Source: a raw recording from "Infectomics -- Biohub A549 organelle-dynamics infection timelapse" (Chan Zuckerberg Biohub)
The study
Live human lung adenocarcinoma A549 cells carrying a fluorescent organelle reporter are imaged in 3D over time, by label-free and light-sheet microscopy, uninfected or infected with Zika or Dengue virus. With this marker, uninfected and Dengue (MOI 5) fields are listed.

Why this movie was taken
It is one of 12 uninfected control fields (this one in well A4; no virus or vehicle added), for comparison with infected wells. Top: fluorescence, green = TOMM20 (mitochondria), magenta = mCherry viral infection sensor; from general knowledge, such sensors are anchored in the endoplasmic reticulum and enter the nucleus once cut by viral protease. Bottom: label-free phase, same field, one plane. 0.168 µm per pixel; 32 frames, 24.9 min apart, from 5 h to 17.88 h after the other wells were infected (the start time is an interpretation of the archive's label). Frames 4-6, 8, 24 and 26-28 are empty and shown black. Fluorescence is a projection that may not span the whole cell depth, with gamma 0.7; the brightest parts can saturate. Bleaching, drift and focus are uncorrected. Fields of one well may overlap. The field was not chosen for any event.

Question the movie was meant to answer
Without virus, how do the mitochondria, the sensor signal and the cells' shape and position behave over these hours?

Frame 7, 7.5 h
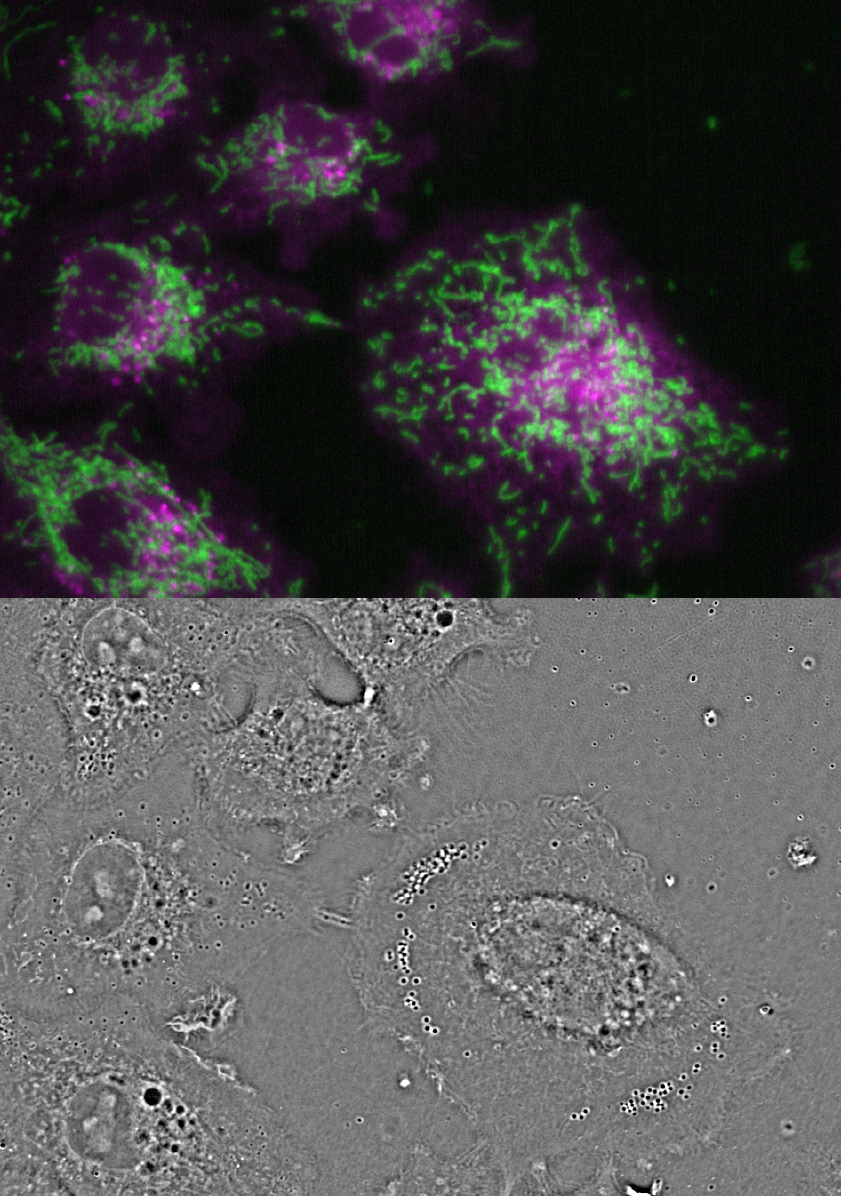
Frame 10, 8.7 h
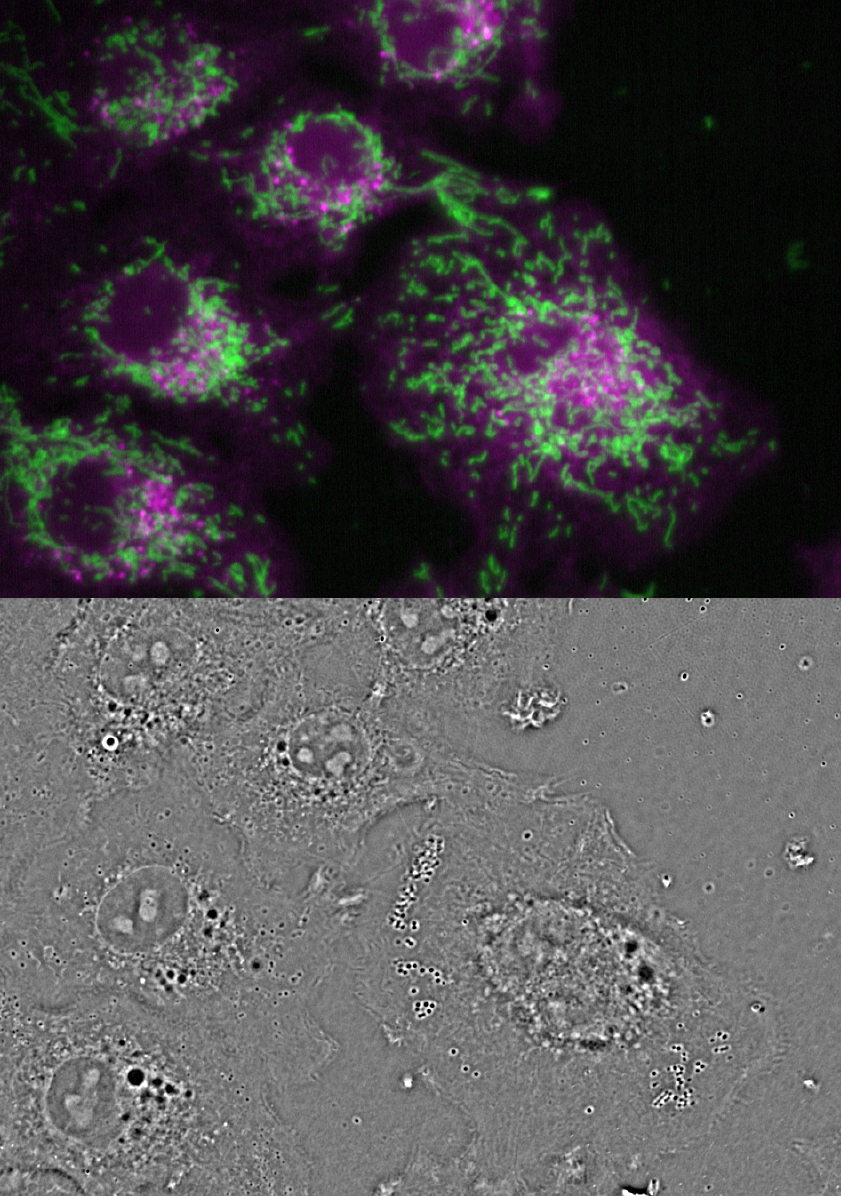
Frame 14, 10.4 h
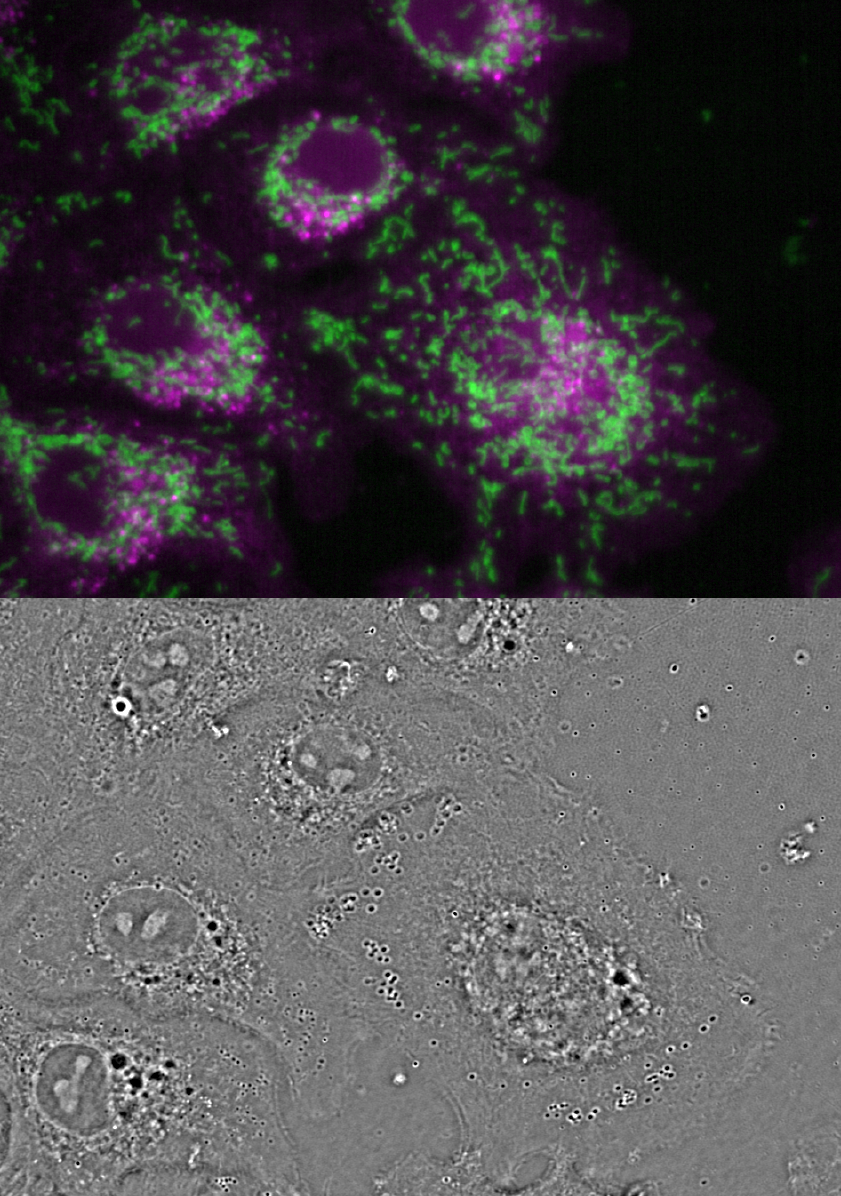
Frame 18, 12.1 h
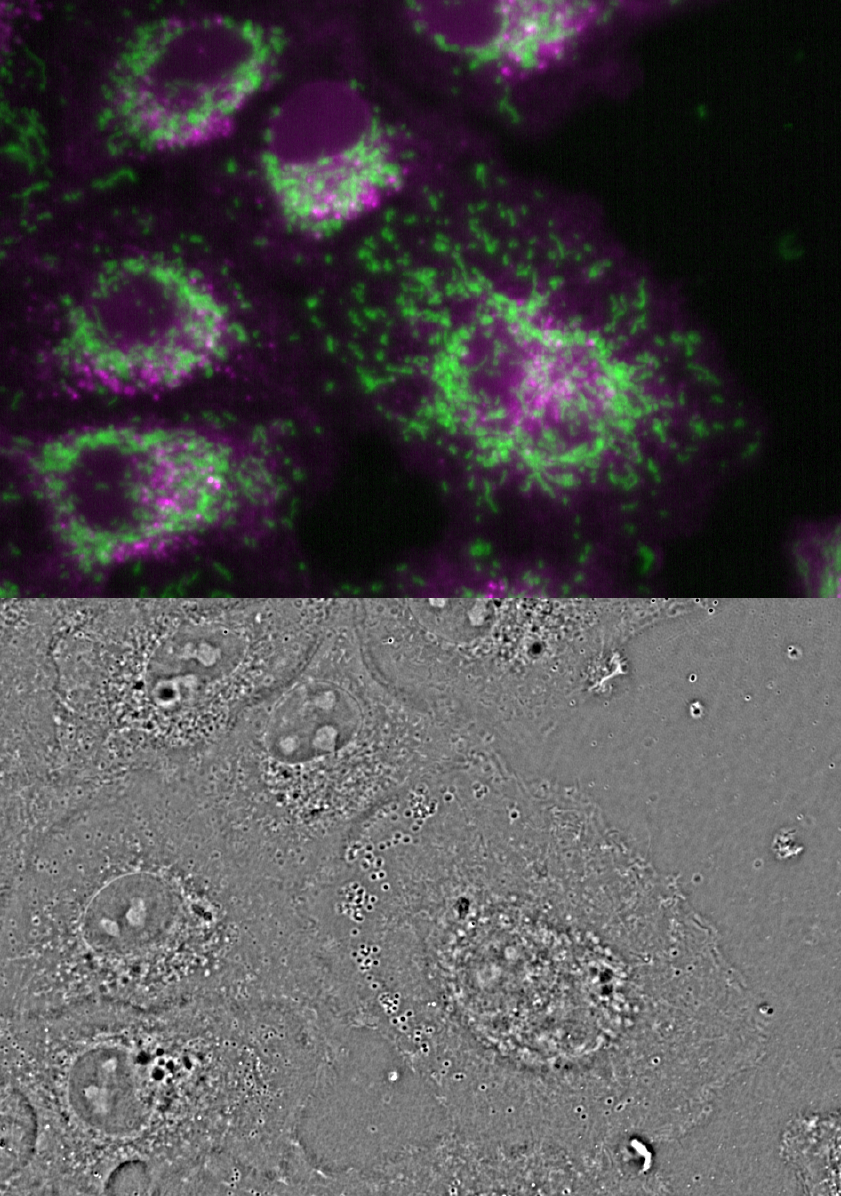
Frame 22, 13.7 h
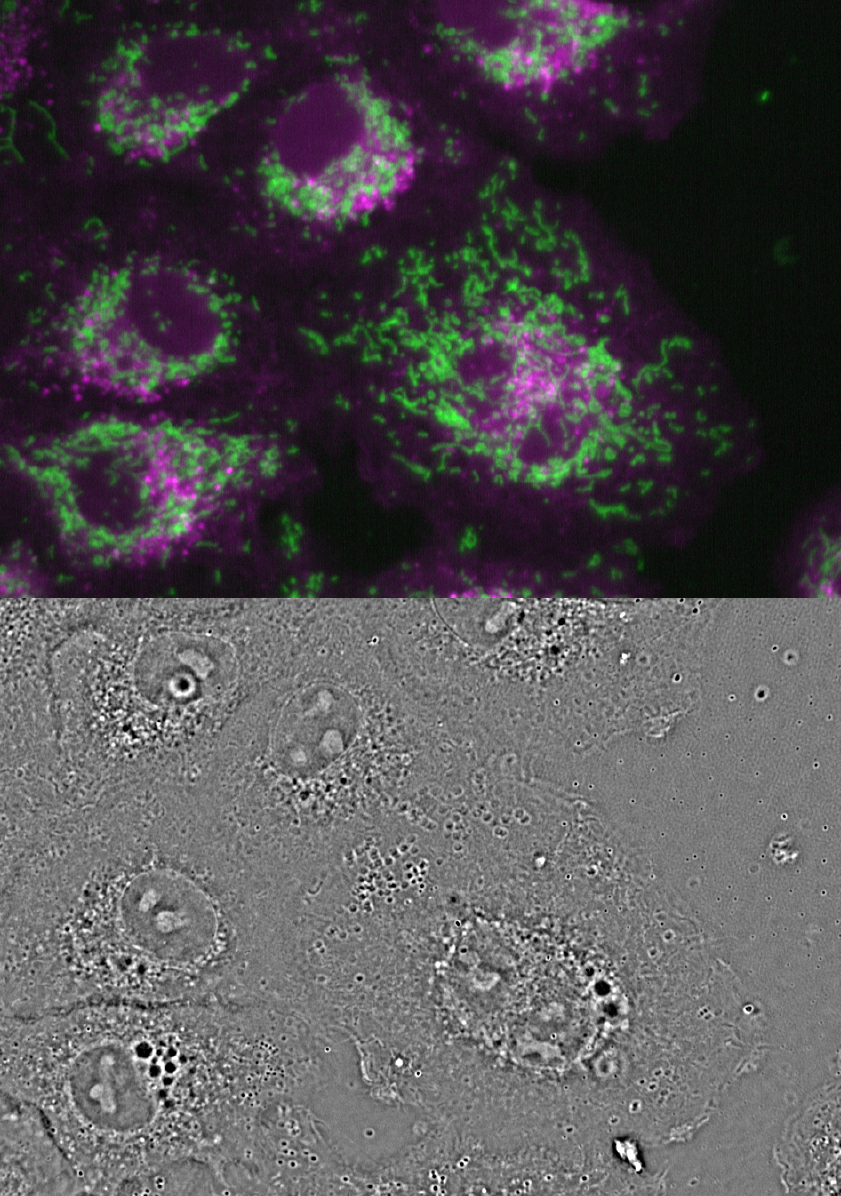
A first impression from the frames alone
Refractile bodies travel as a coherent group part-way around the large cell, in one overall direction after 12 h. The bodies form an arc on the side facing the left-hand cell through about 12.1 h. They compact by 13.3 h, lie toward the upper cell at 13.7-14.1 h, along the upper margin at 15.0 h, and nearer the free edge at 16.6-17.9 h. This sequence suggests circumferential drift of a group rather than random scattering and regrouping. Only this large, probably binucleate cell carries such a peripheral population; neighbours have mainly perinuclear granules. Lipid droplets and late endosomes are often perinuclear, so staying in the lamella for hours is noteworthy. Rotating cortical flow, a shared microtubule track, or a moving anchoring zone are possible causes (inference).

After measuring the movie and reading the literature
Granule group shifts around a giant cell's edge
In one very large uninfected cell, a population of small granules in the thin outer cytoplasm stood at one side for hours and then, over about two hours, came to lie about 45 degrees further round at the upper edge, although whether the same granules travelled could not be tested.

Whether the same granules travelled cannot be tested in this movie: frames are 25 min apart, several are empty, and no marker identifies the bodies. What can be measured is where the population lies.

A very large, apparently binucleate uninfected A549 cell carries dozens of round bodies about 1 µm wide in its thin outer cytoplasm. By clock angle around the nuclear centre, the upper/left group sits near -65° at about 12 h, -54° at 12.9 h, -34 to -38° at 13.3-14.1 h and -8° at 15.0 h, and is mostly at the top afterwards. That is 46° along the margin at a radius of about 30 µm, roughly 0.2 µm/min. The first reader's late drift is therefore in the pixels, in 1 of 2 cells measured.

Several measurements go against a simple moving group. Spread within frames is 25-42°, the mean stalls and once falls back, group count varies 49-86 before 15 h and 34-53 after, and body contrast fades until a strict detector finds 1-15. A small top patch exists before the left patch leaves. Phase is one plane, so change of height or focus could make bodies vanish on one side and appear on another; the fluorescence is a projection, so mitochondria at the same radius may lie at another depth.

Starting at frame 7 missed an opposite displacement, -21 to -66° between 5.0 and 7.5 h. It came with outward movement (21 to 29.5 µm) and with the same shift of mitochondria and sensor, so cell spreading may explain it; it is not evidence of reversible transport. During the late shift, by contrast, two perinuclear droplets stayed put (86/98 to 87/103°), though they wander by up to about 20° later, and the mitochondrial ring moved slightly the other way. Rotation of the nuclear pair and outline was not measured.

This cell is not unique. A giant uninfected cell in field_A_4_001001 keeps two patches at fixed angles (strict threshold), and a binucleate Dengue-exposed cell has a patch that was only viewed.

Relocation of a peripheral vesicle pool is the likeliest reading (about 50%, inferred); local loss with regrouping or refocusing is next (about 30%). Cause is untested. The record has no paper. The nearest opened paper, PMC6922317, shows label-free organelles spinning with the nucleus before mitosis; PMC12387757 shows one-way circulation with the nucleus. What remains new is one cell whose outer granules changed angle without its perinuclear droplets. Minute-scale imaging in 3D with LAMP1, a lipid dye and dextran would decide it.

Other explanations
1. Local loss or fading on the left and separate appearance or gain of focus at the top (about 30%). For: top patch exists before the left one goes; counts vary 49-86; contrast fades; one phase plane. Against: intermediate angles fill in order at frames 21-23-25.
2. Local cytoplasmic or cortical flow (about 10%). For: slow, along the margin. Against: mitochondria at that radius do not follow, though depth differs.
3. Whole-cell or nuclear rotation (about 5% for the late shift). Against: droplets at 86/98 then 87/103°. For: they wander by up to about 20° later; nuclear-pair rotation not measured. For the early shift, cell spreading or reshaping is as likely as transport, since mitochondria and sensor shift too.
4. Detection, threshold or neighbour-cell artefact (about 5%). For: hand-set exclusions; bodies near the upper-left neighbour's border; low threshold used late. Against: shift visible by eye and present, with few bodies, in the strict detector. The control cell was measured at the strict threshold only, so it does not test the low one.
Identity: vacuole-like endosomes, lysosomes or lipid droplets all remain possible; phase contrast can invert off focus, and fluorescence gave no clear mark.

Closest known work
Nearest: PMC6922317 (opened, passages): label-free holotomography; lipid droplets and other organelles spin with the nucleus before mitosis in mouse embryonic stem cells. Same: label-free granules moving around the nucleus, varying over time. Differs: there the nucleus rotates; here the perinuclear droplets do not turn during the late shift, bodies are far out in the lamella, no division seen.
PMC12387757 (opened, passages): isolated Caco-2 cells, nucleus and cytoplasm circulate clockwise at about 50°/h. Differs: always one way and with the nucleus.
PMC3483219 (opened, passages): lysosomes cluster in peripheral protrusions after rabip4'/AP-3 loss, and in 15% of control HEK293T cells. Same: peripheral clusters. Differs: marker-based, no travel along the margin in the passages read.
PMC7923692 (opened, passages): mTORC1 and lysosomes near focal adhesions, a possible docking site; no circumferential shift in the passages read.
PMC4446796 (abstract only): droplets and mitochondria disperse together in starvation.
PMC13703789 (abstract only): peripheral lysosomes and focal adhesions.
Left as new: only a shift along the margin without the perinuclear droplets or mitochondria, in one cell.

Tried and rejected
Strict body threshold: good to about 14 h, then few bodies, so a lower one was used. Fluorescence at bodies versus same-radius controls: green higher in most frames, sensor about equal or slightly higher; no identity, since controls may fall outside the cell. Single-body tracking not attempted. Constant-handed circulation rejected: early and late shifts are opposite. 'Only this cell has such a population' rejected. In the first version of this report I called the shift reversible at constant radius and uncoupled from mitochondria; checks contradict that for the early shift. I also gave a body-number variation (25-34%) that no call computed, a minimum of 50 where a check gives 49, and '0 of 5' for the shift although the Dengue cell was not measured. All are withdrawn.

